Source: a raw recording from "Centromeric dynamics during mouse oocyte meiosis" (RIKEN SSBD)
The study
The collection holds confocal time-lapses of mouse oocytes in meiosis, on SUMO, PIAS ligases, Sgo2 and PP2A at centromeres, and on centromeric cohesion.

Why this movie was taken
It is one of several recordings of oocytes expressing mNeonGreen-PIAS1(dn), the dominant-negative C350S form of this SUMO ligase; others in the set express mNeonGreen-CENP-C. It was not chosen for what it shows and may be uneventful. Left panel: fluorescence, with the PIAS1(dn) fusion in green and H2B-mCherry (chromosomes) in magenta, a maximum projection of 10 planes 2.7 µm apart, so depth is lost. Right panel: transmitted light, middle plane only. Each field is 30 µm wide (0.068 µm per pixel), so only part of the oocyte may be in view. There are 59 frames about 15 min apart, from 0 to 872.7 min; one is missing and black. The meiotic stage at the first frame is not recorded. Whole-field jumps are probably the microscope re-centring on the chromosomes. Images are smoothed, gamma 0.8, with one fixed contrast per channel for this movie; a weak channel can show mostly background, and bleaching is uncorrected.

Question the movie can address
Where is the PIAS1(dn) fusion over time, and what do the chromosomes do in an oocyte expressing it?

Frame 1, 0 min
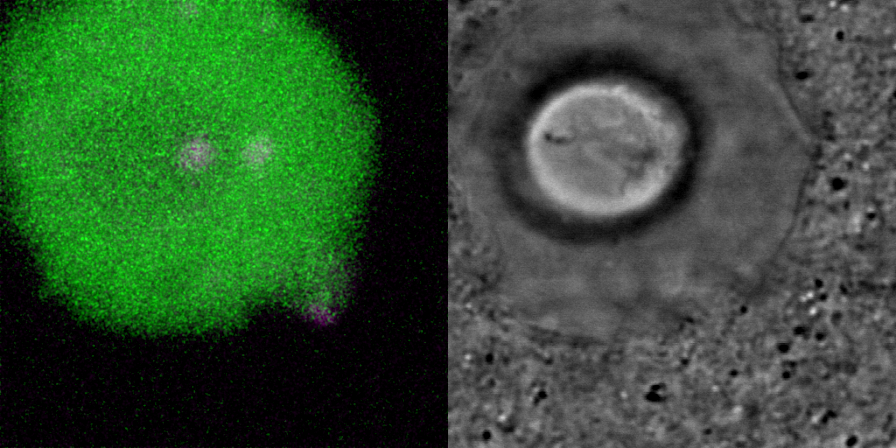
The system is a fully grown-looking mouse oocyte still arrested in prophase of meiosis I. Its nucleus, the germinal vesicle, is intact: transmitted light shows a smooth nucleoplasm about 25 µm across, enclosing one large, round nucleolus and bordered by granular cytoplasm. The PIAS1(dn) fusion fills this nucleus and is almost absent from the cytoplasm, so it is being imported and retained behind a working envelope. Its slightly lower signal around part of the nucleolus probably reflects partial exclusion, blurred by the projection.

H2B-mCherry marks only a few weak clumps, two over or beside the nucleolus and one at the nuclear edge. These are probably compact heterochromatin where centromeres cluster; individual bivalents are not resolved, and the strong nuclear fusion signal may mask fainter chromatin.

In normal oocytes, rising CDK1 activity dissolves the envelope, chromosomes condense, and a spindle aligns the bivalents. Separase then cuts arm cohesin so homologues part, while Sgo2–PP2A protects centromeric cohesin until meiosis II. PIAS ligases help attach SUMO to chromosomal proteins; the C350S mutant should compete with the active enzyme. The movie can test where this mutant goes once the nucleus opens, and whether chromosomes still condense, align and separate; without a control here, it cannot assign cause.

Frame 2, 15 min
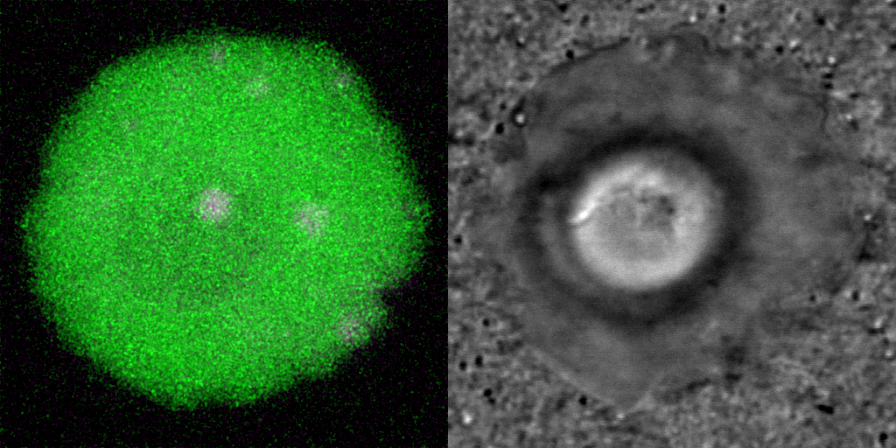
The oocyte stays in prophase arrest: the PIAS1(dn) fusion still fills the germinal vesicle with almost none in the cytoplasm, so the envelope is holding. With the whole nucleus now in the field, it measures about 25–27 µm across. Its outline is uneven, with a dent beside the peripheral chromatin clump, but an uneven edge without leakage is not evidence of breakdown.

The chromatin has moved inside the nucleus. The two H2B clumps near the nucleolus are now about 6–7 µm apart instead of 4, and one lies clear of the nucleolar outline; the clump at the nuclear edge has also shifted relative to the nucleolus. Rolling of the nucleus could produce this in a projection, as could real chromatin movement, possibly driven by cytoplasmic actin agitating the nucleus, as known in other mouse oocytes. Several fainter clumps near the opposite edge were mostly out of view before, so they need not mean condensation. The fusion shows no clear enrichment on any clump.

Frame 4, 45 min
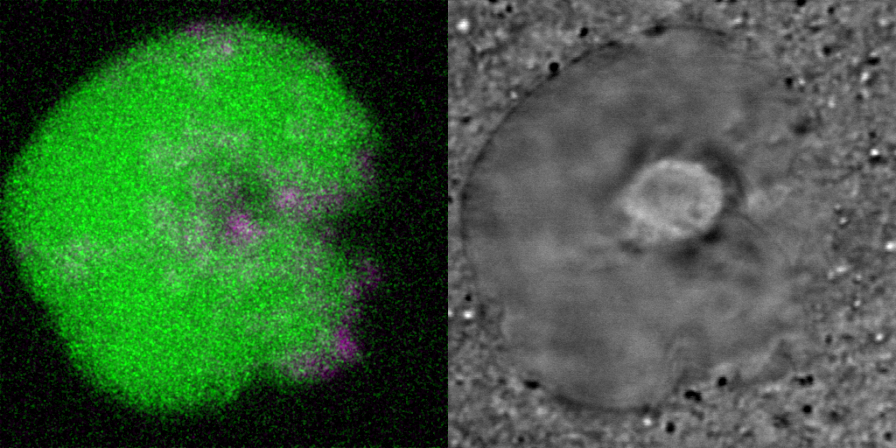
The oocyte is leaving prophase arrest, and germinal vesicle breakdown is beginning. The nucleolus keeps its roughly 10 µm width until 30 min, then measures only 5–7 µm at 45 min. An off-centre plane could exaggerate this, but the matching small gap in the PIAS1(dn) signal supports real disassembly, probably as CDK1 activity rises.

H2B-marked chromatin is now clearer, as clumps against the shrinking nucleolus, a strand running from it, and patches along the nuclear edge. This fits condensation, although locally weaker fusion signal also unmasks it; bivalents are still unresolved.

The envelope folds inward beside the peripheral chromatin, deeply by 30 min, and by 45 min that side is ragged and blends into granular cytoplasm while the opposite side stays smooth. In hindsight the earlier dent may have begun this remodelling; microtubule pulling is one possible cause. The envelope is probably already leaking: between 30 and 45 min the PIAS1(dn) signal dips in the nucleus and nearly doubles, from a very low level, in the surrounding cytoplasm, most strongly beside the ragged edge. Most of the fusion is still nuclear, and it shows no enrichment on chromatin.

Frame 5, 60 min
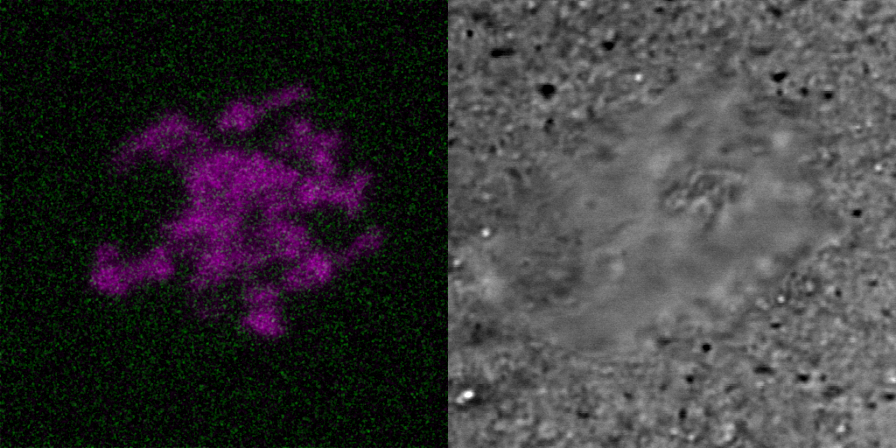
The oocyte has undergone germinal vesicle breakdown and entered prometaphase I. The envelope finished losing its barrier function within this 15-min interval: the PIAS1(dn) fusion, still concentrated in the nucleus at 45 min, is now spread as a weak, diffuse signal, and the smooth nuclear border has become an irregular clear zone with granular cytoplasm along its edges. Dilution explains the loss best, because the cytoplasm brightens slightly as the nucleus empties, and in a typical 75–80 µm oocyte a 25 µm nucleus holds only about 3% of the volume. Some degradation remains possible. The remaining signal shows no enrichment on chromosomes, though a small bound pool could be hidden in noise.

H2B now marks thick, connected clumps and short arms spanning about 20 by 17 µm, with a dense centre. This supports condensation, probably driven by CDK1 and condensin, although loss of the overlying fusion signal also reveals chromatin. Bivalents remain unresolved and unaligned. Only a rough patch about 5 µm wide remains where the nucleolus was, supporting its disassembly. No spindle is discernible yet.

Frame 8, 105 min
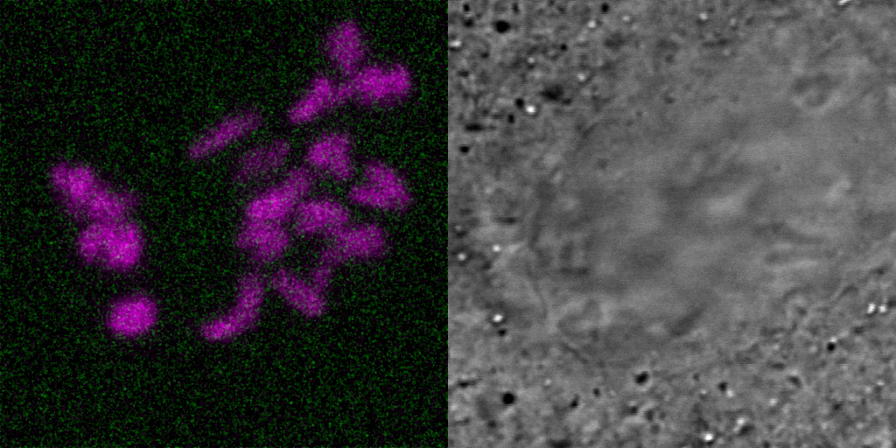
The oocyte is in early prometaphase I, and its chromatin is resolving into separate bivalents. The joined H2B mass tightens into denser clumps by 75 min, opens into rods through 90 min, and by 105 min forms about 15–18 compact bodies. The expected 20 bivalents would fit if some overlap. Condensin and topoisomerase II probably drive this shortening and disentangling, so an oocyte carrying PIAS1(dn) can still individualise its chromosomes.

The chromosomes stay within roughly 20 µm until 90 min, then spread to about 24 by 21 µm, with a few lying 4–6 µm from the rest. This uneven split, without prior alignment, is not anaphase. Growing microtubules probably push chromosomes outward, as known in normal oocytes, but no spindle is visible.

The nucleolar remnant is gone by 75 min. Thin lines now edge the organelle-poor zone, probably envelope remnants or ER; the fusion does not reaccumulate inside, so no working nucleus has re-formed. It remains near background, without chromosomal enrichment.

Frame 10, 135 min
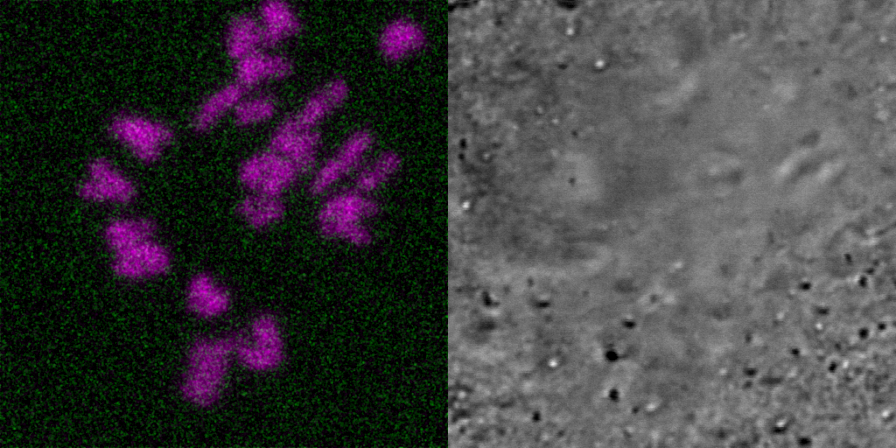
The oocyte remains in prometaphase I, with its bivalents moving further apart rather than lining up. The H2B-marked set widens from about 24 by 21 µm to roughly 26 µm each way by 120 min, and by 135 min still spans about 27 by 23 µm. A few chromosomes may lie outside the field. About 18–20 bodies can now be picked out, closer to the expected 20 bivalents, which supports continued individualisation.

By 135 min several bivalents form an open arc facing a denser group across a chromatin-free gap 5–8 µm wide. In normal oocytes, a growing microtubule ball carries chromosomes outward on its surface into a belt; this arrangement could be the start of one, but projection loses depth and no spindle is discernible. The scatter has no aligned plate before it, so it is not anaphase.

The organelle-poor zone loses its sharp border as granular cytoplasm encroaches, probably as envelope remnants disperse. PIAS1(dn) stays near background, without enrichment on bivalents.

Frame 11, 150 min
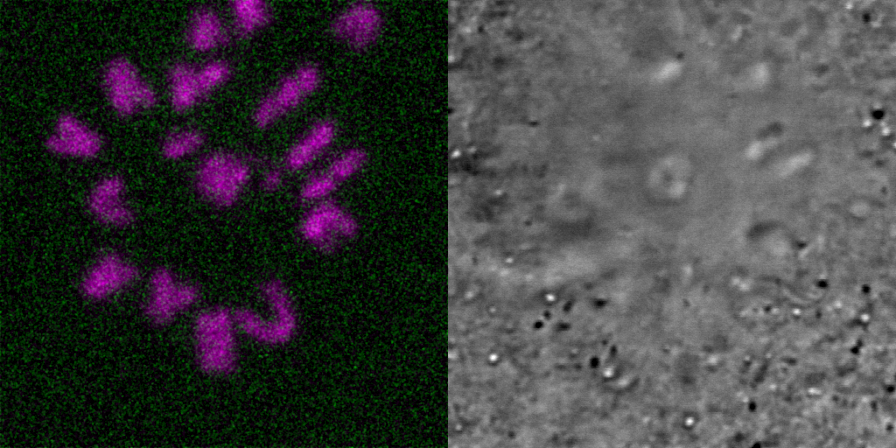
The oocyte is still in prometaphase I, with its bivalents now redistributing into a more open arrangement without spreading further. The dense group of 135 min has come apart: about 17–18 bodies are visible, most with clear space around them, and some may overlap or lie outside the field. Their span stays near 25 by 22 µm, cut off at one edge. Most now form a loose, incomplete ring about 18–20 µm across, which strengthens the prometaphase-belt reading. Microtubules probably drive this sorting, but no spindle can be discerned.

A few bivalents remain inside the ring. One rounded body about 3 µm wide shows a small central dip in the middle transmitted-light plane, so it may be a ring bivalent seen face-on; its apparent focus argues against every bivalent lying on an outer shell. Others are rods or a hook, shapes expected from different crossover positions and viewing angles.

PIAS1(dn) remains diffuse near background, with no enrichment on the bivalents.

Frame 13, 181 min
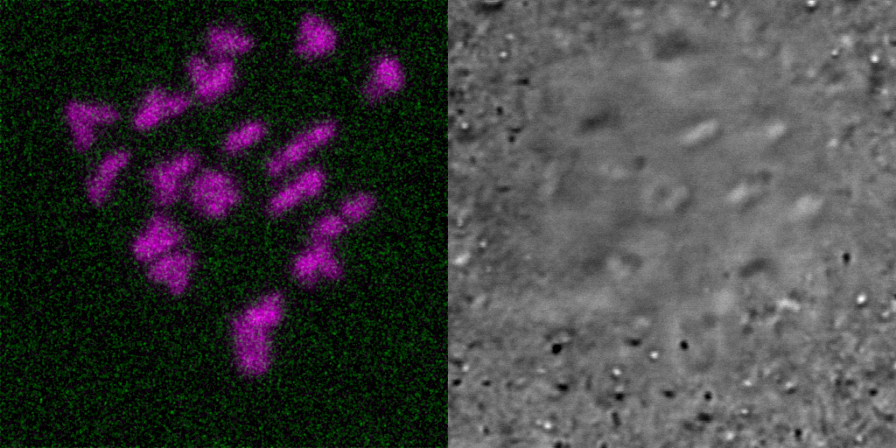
The oocyte remains in prometaphase I, and its bivalents are still being rearranged rather than gathered onto a plate. Their overall spread barely changes, at about 23 by 24 µm, but the open ring loses its shape. By 166 min more bodies lie inside it, and by 181 min those on one side have shifted inward or paired up around the rounded bivalent. This weakens my earlier belt reading: the ring was transient, or partly a projection effect.

Several rod-shaped bivalents lie nearly parallel, including neighbours that were already parallel at 150 min. A shared axis could mean that microtubules are beginning to stretch homologues toward opposite poles. However, many other bivalents are bent or differently oriented, so general bi-orientation is not established.

About 17–19 bodies remain distinguishable, and the rounded one keeps its ring-like outline, arguing against homologue separation. Granular organelles still stay outside the central clear zone, perhaps excluded by an assembling spindle that cannot be seen. PIAS1(dn) remains near background.

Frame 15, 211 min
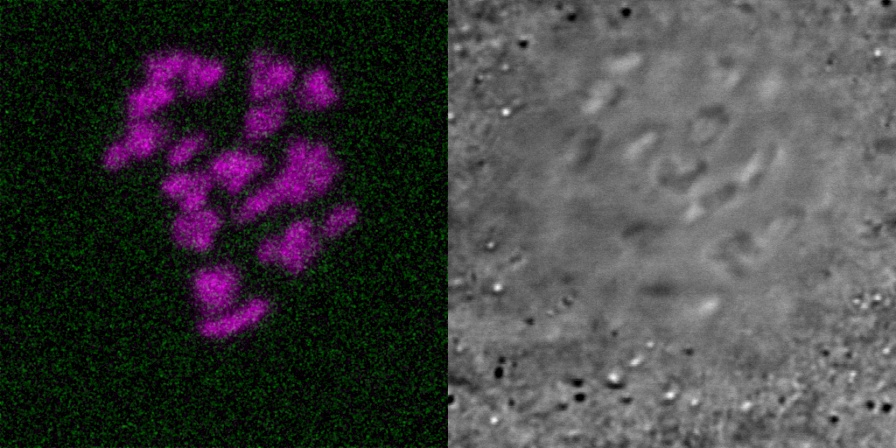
The oocyte is still in prometaphase I, but its bivalents have begun to gather. The H2B-marked set shrinks from about 23 by 24 µm to 18 by 20 µm by 196 min, then more slowly to about 17 by 19 µm, reversing the earlier spread. This probably marks early congression, with microtubule motors and kinetochore attachments drawing bivalents inward. Rotation of the set could shorten its projection, but narrowing in both directions makes rotation alone less likely. There is no plate yet.

Several rods still share the slanted axis seen at 181 min, and at the tapered end of the group one rod separates from a rounded neighbour and turns toward it. This modestly strengthens the case for a developing spindle axis, though no spindle is discernible. The two central parallel rods now overlap with neighbours, so about 15–17 bodies can be counted; this is crowding rather than loss. Ring-like outlines in transmitted light suggest that homologues remain joined.

PIAS1(dn) stays near background, without chromosomal enrichment.

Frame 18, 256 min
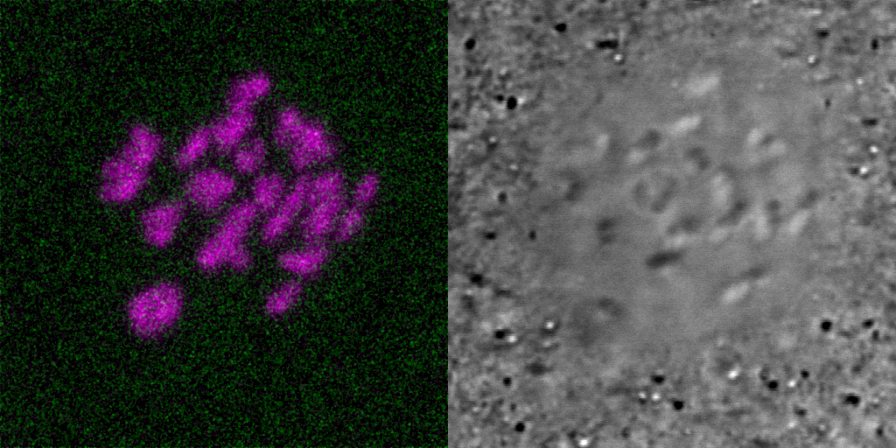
The oocyte is still in prometaphase I. Its bivalents have stopped gathering, but they increasingly share one axis. The H2B-marked set lengthens to at least 21 µm by 226 min, cut off by the field edge, and at 256 min spans about 19 by 18 µm. The compaction I called early congression has therefore paused rather than led to a plate.

Rods on one side line up nearly parallel by 226 min. By 256 min most rods across the group share that slant, several side by side. This strengthens the case for a spindle stretching homologues along a common axis, probably as kinetochores gain opposing attachments, although no spindle is visible and some bodies remain rounded or crosswise.

One large rounded body lies apart from the rest, perhaps poorly attached; the 30-min gap prevents tracing its identity. About 18–20 bodies are distinguishable, and one near the centre keeps a ring outline in transmitted light, so homologues appear still joined. PIAS1(dn) stays near background, without chromosomal enrichment.

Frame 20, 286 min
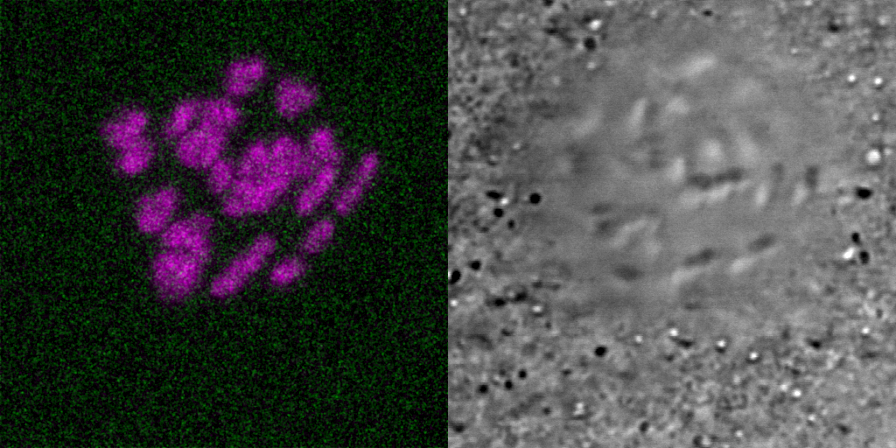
The oocyte remains in prometaphase I. Its bivalents are coming under tension along a shared axis, but they have not formed a plate. By 271 min most rods lie parallel, and at 286 min several still do, including a slender one about 5 µm long. This supports kinetochore pulling on opposite homologues, although no spindle is visible.

One neighbouring rod, about 5 µm long with a thin waist at 271 min, is probably now the two small bodies lying in line on the same slant. The middle plane shows a nearly continuous rod there, so this may be one strongly stretched bivalent. Premature homologue separation, or two overlapping bivalents moving apart, cannot be excluded.

The rounded body set apart at 256 and 271 min now touches a neighbour, perhaps through late attachment. Central rods have crowded into a clump, leaving about 15–18 distinguishable bodies, while the set narrows only slightly, to about 19 by 16–17 µm. PIAS1(dn) stays near background, without chromosomal enrichment.

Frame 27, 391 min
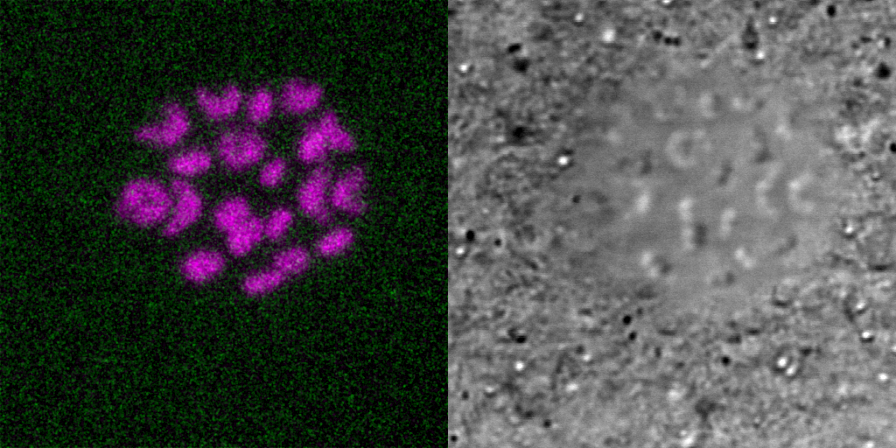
The oocyte is still before anaphase I, and its bivalents have lost their shared slant and settled into an evenly spaced group. Parallel rods persist at 301 min but shorten and vary in direction from 331 min. By 391 min the set is about 17 by 15 µm. Many bodies look sharp together in the single transmitted-light plane, so they may form a thin layer: a metaphase-like plate seen nearly face-on, with the spindle axis now pointing along the line of sight. The rounded organelle-poor zone fits this, but no spindle is visible. Partial loss of tension, or continued prometaphase scatter, remains possible.

About 18–20 bodies can be counted, and ring and horseshoe outlines remain, so most homologues are probably still paired. Two-lobed bodies recur on the side of the earlier split pair, some joined into rods by 361 min. This favours stretched bivalents over premature separation, although identities cannot be traced. PIAS1(dn) stays near background.

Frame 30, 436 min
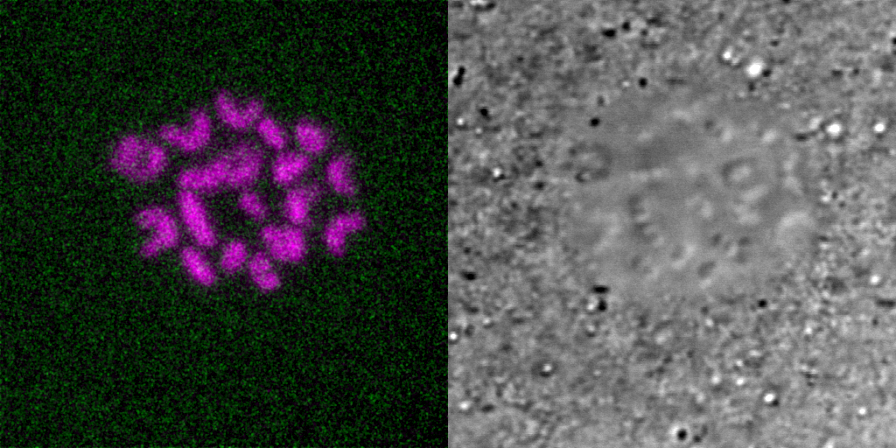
The oocyte remains before anaphase I, and its bivalents now keep their places for long enough to follow, as expected of chromosomes held by a spindle rather than scattering. The H2B-marked set stays about 17 by 14 µm, and around the rim most bivalents keep the same neighbours while the set appears to turn partly about its centre.

The arrangement strengthens the face-on plate reading. Several horseshoe-shaped bivalents at the rim open outward, several smaller bodies lie inside, and the organelle-poor zone surrounds the group. In other cells, larger chromosomes and outward-pointing arms often occupy the plate edge. No spindle is visible, so this is inference.

Local shuffling continues: the large rim body draws away from its crescent neighbour, and a ring-shaped bivalent comes to overlap a rod. A two-lobed rod about 5 µm long at 406 min becomes two bodies by 436 min, probably abutting bivalents. My earlier preference for stretched bivalents was therefore too strong.

About 17–18 bodies are distinguishable. PIAS1(dn) is still weak and diffuse, without chromosomal enrichment, but it has been climbing slowly and is now nearly twice as bright on the display scale as just after envelope breakdown. New fusion is probably still being made and staying soluble.

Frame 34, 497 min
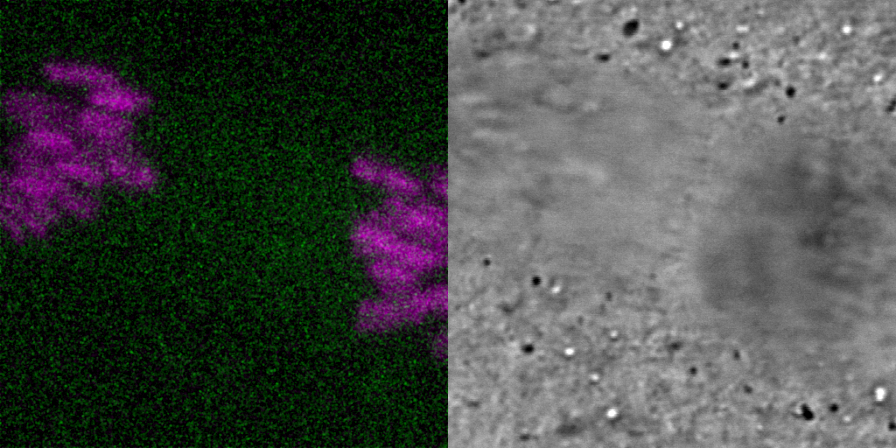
The oocyte has entered anaphase I: homologues have separated toward opposite spindle poles. At 481 min they still form one plate, but by 497 min two H2B-marked sets lie about 13 µm apart at their facing edges. Separase has probably cut arm cohesin after APC/C activation, letting spindle forces part them about 7–7.5 h after envelope breakdown. No lagging chromosome or bridge is visible between the sets, but both are cut off, so equal segregation cannot be checked.

The plate turned from face-on through oblique at 451 min to nearly edge-on by 466 min, supporting the face-on reading. Spindle or whole-oocyte rotation could explain this. Transmitted light now shows fibrous striations across the organelle-poor zone, the first direct sign of a spindle. Bivalents stretch along these fibres at 466–481 min, except rounder ones at one plate edge.

PIAS1(dn) does not prevent homologue separation here. At 497 min its diffuse signal is clearly stronger between the two sets than in the cytoplasm on either side, peaking nearer one set; this patch was absent at 481 min. Brief gathering of the fusion in the anaphase midzone could cause it, or more soluble protein in an organelle-free space. None concentrates on chromosomes.

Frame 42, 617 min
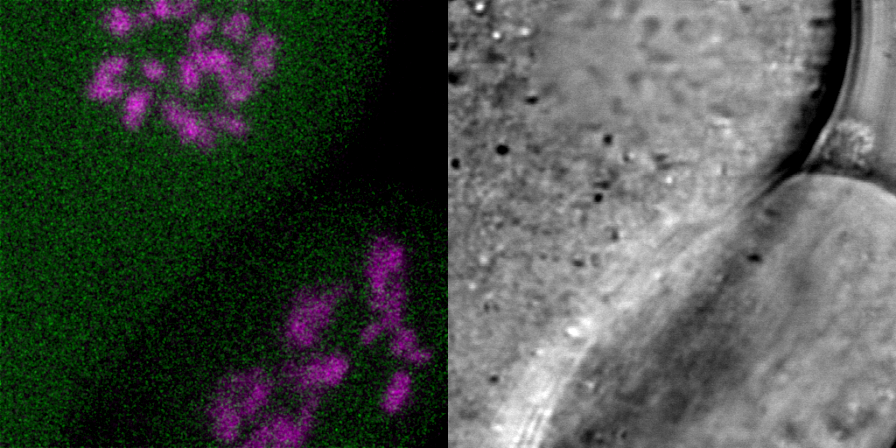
The oocyte has finished meiosis I and is moving directly into meiosis II. After anaphase, the set left in the oocyte, the only one in view, draws into a dense mass about 7–8 by 10 µm by 527 min, with rods no longer distinct. By 557 min a dim cleft in the diffuse cytoplasmic signal already separates the oocyte from a neighbouring lobe, and by 572 min folded membrane borders a rounded cell holding its own H2B-marked chromatin, the first polar body. An undetected bridge could persist, and its full size lies outside the field.

By 587 min both sets reopen into distinct bodies. In other mouse oocytes a brief, partial decondensation precedes this (PMC6680117), but no swollen nucleus is seen here. The polar-body set, a tight plate at 572 min, is scattered clumps by 617 min. The bodies in the oocyte are probably sister pairs, but sister cohesion is not resolved, and some single chromatids could be among them. Renewed CDK1 activity normally suppresses nuclear reassembly here, and the PIAS1(dn) fusion forms no nuclear pool.

Dark extracellular space shows that the diffuse signal belongs to the cells. Oocyte and polar body are equally bright at 572 min, but by 617 min the oocyte is nearly twice as bright, as if new fusion were made mainly there; a difference in depth could add to this. Both sets are cropped or overlapping, so equal segregation remains unchecked.

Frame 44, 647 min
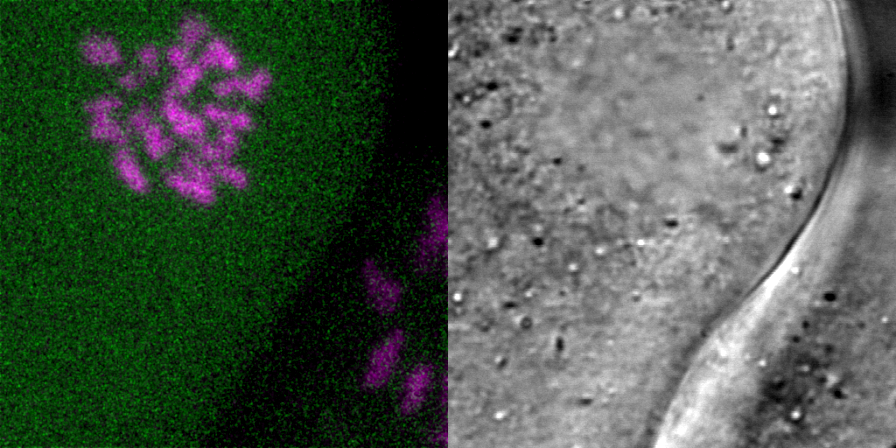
The oocyte remains in early meiosis II, apparently prometaphase II, with its chromosomes condensed and no plate clearly formed. The whole oocyte set is now in view, about 13 µm across. Roughly 20–24 bodies or lobes can be picked out, which fits the 20 sister pairs expected and argues against gross missegregation. The count cannot show whether every pair is intact: overlap hides some bodies, two-lobed pairs count twice, and a few separated sister chromatids could pass unnoticed. The bodies shuffle but the set does not spread, and it stays 7–8 µm from the nearest cell edge. An organelle-poor zone surrounds it, probably a spindle region, although no fibres are visible.

Polar-body chromatin resolves into more widely separated bodies, without a plate or visible decondensation. It probably lacks an organised spindle, but most of this set is now outside the field. The oocyte–polar-body boundary sharpens from a blurred overlap into a distinct membrane line, probably because one cell shifted against the other or the focal plane changed.

PIAS1(dn) signal brightens further in the oocyte cytoplasm while fading in the polar-body region. It stays diffuse, with no chromosomal enrichment or nuclear pool.

